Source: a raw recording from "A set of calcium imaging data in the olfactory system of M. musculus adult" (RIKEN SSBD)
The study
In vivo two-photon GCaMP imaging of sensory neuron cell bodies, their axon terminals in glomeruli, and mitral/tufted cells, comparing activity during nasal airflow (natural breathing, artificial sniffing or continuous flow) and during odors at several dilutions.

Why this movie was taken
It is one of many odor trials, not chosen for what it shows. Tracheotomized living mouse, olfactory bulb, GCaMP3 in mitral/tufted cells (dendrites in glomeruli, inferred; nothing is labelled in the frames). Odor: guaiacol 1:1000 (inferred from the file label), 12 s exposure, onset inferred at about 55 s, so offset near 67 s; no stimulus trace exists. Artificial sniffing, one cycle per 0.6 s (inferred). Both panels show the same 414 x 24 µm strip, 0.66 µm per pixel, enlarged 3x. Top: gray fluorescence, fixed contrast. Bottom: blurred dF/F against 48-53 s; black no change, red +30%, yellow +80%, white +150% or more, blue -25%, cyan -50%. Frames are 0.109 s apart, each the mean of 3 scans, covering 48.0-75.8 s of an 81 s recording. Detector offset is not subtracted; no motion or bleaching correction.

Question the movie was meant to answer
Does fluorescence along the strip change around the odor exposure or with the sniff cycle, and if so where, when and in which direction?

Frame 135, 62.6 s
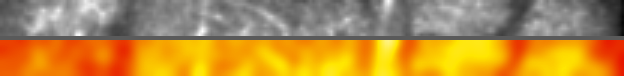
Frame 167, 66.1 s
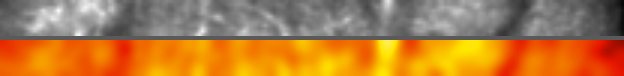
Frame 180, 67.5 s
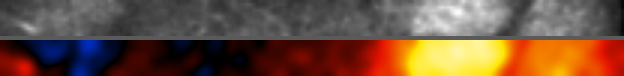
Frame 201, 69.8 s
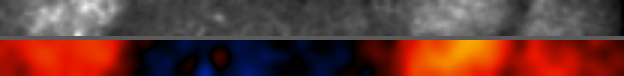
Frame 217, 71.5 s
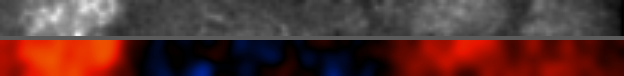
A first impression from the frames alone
Late glomerulus rebounds to near its early peak exactly as the early glomeruli collapse. Seen: it rises from about 62% at 66.6 s to about 105% by 67.6 s while the early group falls to its resting mean or below. It stays at 85-92% until 68.4 s, longer than an ordinary late crest. The far patch rises only from about 36% to 53%. Recovery to a level last reached some ten seconds earlier shows that its decline during odor was not irreversible loss of signal or capacity. Inference: removal of lateral inhibition driven by the early group fits, and the smaller effect in the more distant patch could reflect distance, but adaptation of the far patch or a receptor off-response could do the same.

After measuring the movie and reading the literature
Late glomerulus brightens again when odor stops
When a 12-second smell ends, one spot in one mouse's olfactory bulb brightens again for about a second just as its neighbors go quiet, in four of four repeats, but the movies cannot show whether the neighbors had been holding it down.

The tests that would settle the cause (sensory terminals, blocked inhibition, silenced early glomeruli) are not in this dataset's offered movies, and the indirect test I could run is mixed. What follows separates seen from inferred.

Seen: in one field of mouse olfactory bulb, several glomeruli respond to guaiacol in the first sniff and one, just past a sharp border, rises about a second later. When the early ones collapse at odor end, the late one rises again in 4 of 4 trials, by 0.11-0.24 dF/F averaged over two sniffs, more than any same-length step during odor or baseline. In the main movie it goes from 0.72 to 0.92 while the early group goes from 0.46 to zero, peaking at 1.02 against an odor maximum of 1.14. It regains 74-100% of its smoothed odor peak, so its decline during odor was not irreversible loss of signal.

Could processing do it? Sniff-averaging, the core of the region alone, and the separate gray panel all keep the rise; lateral shift and saturation are negligible. Detector offset only scales dF/F. Axial motion cannot be excluded directly, but would have to repeat at each offset with opposite signs in neighbors.

Two corrections. The far patch has no clear net rise in any trial; the quoted one starts at a sniff trough. Yet its steady decline stops at offset in all four, so it is weakly affected. And the late rise and early fall are simultaneous within a frame, with no order.

Inferred: some drive or calcium outlasts early activity (tau about 2 s against 0.5 s), so losing a fast inhibition would give a second rise. Reading the antiphase sniff ripple as subtraction, with constant drive, predicts the late rebound in 3 of 4 trials but fails in the far patch in 4 of 4, partly because drive there is declining. The far ripple also keeps its phase and half its size when the early ripple shrinks six- to eightfold. Antiphase is therefore not mainly inhibition from the imaged early group. Release of bulbar inhibition from some source remains my first choice (about 50%); a sensory or falling-concentration effect is next (about 27%) and fits the simultaneous timing equally well. Distance is untestable with one glomerulus per distance.

The nearest paper I opened, PMC13066794, reports anticorrelated offset responses in mouse mitral/tufted glomeruli and proposes release of inhibition; PMC11908152 links interglomerular inhibition to non-monotonic concentration curves. The source paper was unavailable. What is left is a repeatable, sniff-resolved example in one glomerulus: a new case of a known kind.

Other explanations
1. Falling-concentration effect or off-response in sensory input (relief of depolarization block or antagonism as odor washes out), about 27%. For: slow tail; simultaneous timing fits a common input change. Against: nothing measured here. It overlaps with the best reading, since increasing-then-decreasing concentration curves can arise from interglomerular inhibition (PMC11908152).
2. Slow or prolonged glomerulus-specific excitation, or feedback excitation at offset, about 15%. For: glutamate onto mitral/tufted dendrites already shows slow rises and slow returns (PMC8059884). Against: a slow return alone gives no second rise.
3. Intrinsic post-inhibitory rebound, about 5%. Against: the glomerulus was strongly active before offset.
4. Artefact (axial motion, focus, sniff aliasing, display), about 3% for the late glomerulus: four repeats, registration, sniff-averaging, and the same step in the independent gray panel (+0.37, +0.38, +0.44, +0.21) argue against it. Axial motion cannot be measured directly in one plane. Sniff phase explains most of the quoted far-patch rise.
5. Distance-dependent inhibition: not testable with one glomerulus per distance. The rebound is flat across the late glomerulus, and one optogenetic study found inhibitory spots about equally frequent to 1 mm (PMC6367436).

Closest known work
Nearest: PMC13066794 (opened; passages only): two-photon imaging of mitral/tufted glomerular dendrites in mouse; ON and OFF patterns anticorrelated, rebound excitation after suppression mentioned, release of odor-evoked inhibition proposed. Same: tissue, signal, offset, proposed mechanism. Left as new here: a roughly one-second second rise in an already excited glomerulus, resolved against artificial sniffs, in one glomerulus of one field.
PMC11908152 (opened): non-monotonic mitral/tufted concentration curves explained by interglomerular inhibition; offsets not found in the passages read.
PMC8059884 (opened): slow, facilitating or outlasting glutamate drive; little evidence for suppression by lateral inhibition.
PMC3578271 (opened): OFF responses in juxtaglomerular neurons, timed to offset; other cells.
PMC6367436 (opened): lateral inhibition sparse and not distance-dependent to 1 mm.
PMC3610170 (opened): apparent offset responses from sniff bursts in awake mice; here the ripple continues near 0.6 s.
PMC6597857 (opened): mitral/tufted dynamics more diverse than sensory input under artificial inhalation.
PMC7335155 (opened): antagonism in sensory neurons; no offset passage matched.
PMC3761593 (Patterson et al. 2013, odor afterimage): not in the open collection, unread.

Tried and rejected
Dynamic disinhibition model: free fit gave negative decay rates and diverging simulations in all trials; discarded. My first timing claim, late about one frame after early, came from a noise-dependent z threshold; with half-change thresholds the order vanishes (trial 4: late first), so it is withdrawn. My first statement that the far patch shows no effect is narrowed: no net rise, but its decline stops. Gray-panel dF/F is exaggerated because the display subtracts a floor. Trial 1 pairs the weakest early start with the strongest late one (0.72 and 0.41; others 0.88-1.01 and 0.21-0.37), but trials 2-4 alone are not consistently ordered, n = 4, and trial order confounds it. A small process at lower left stands out after offset because its surroundings dim; its corner falls in every trial, so it is not a second offset response.

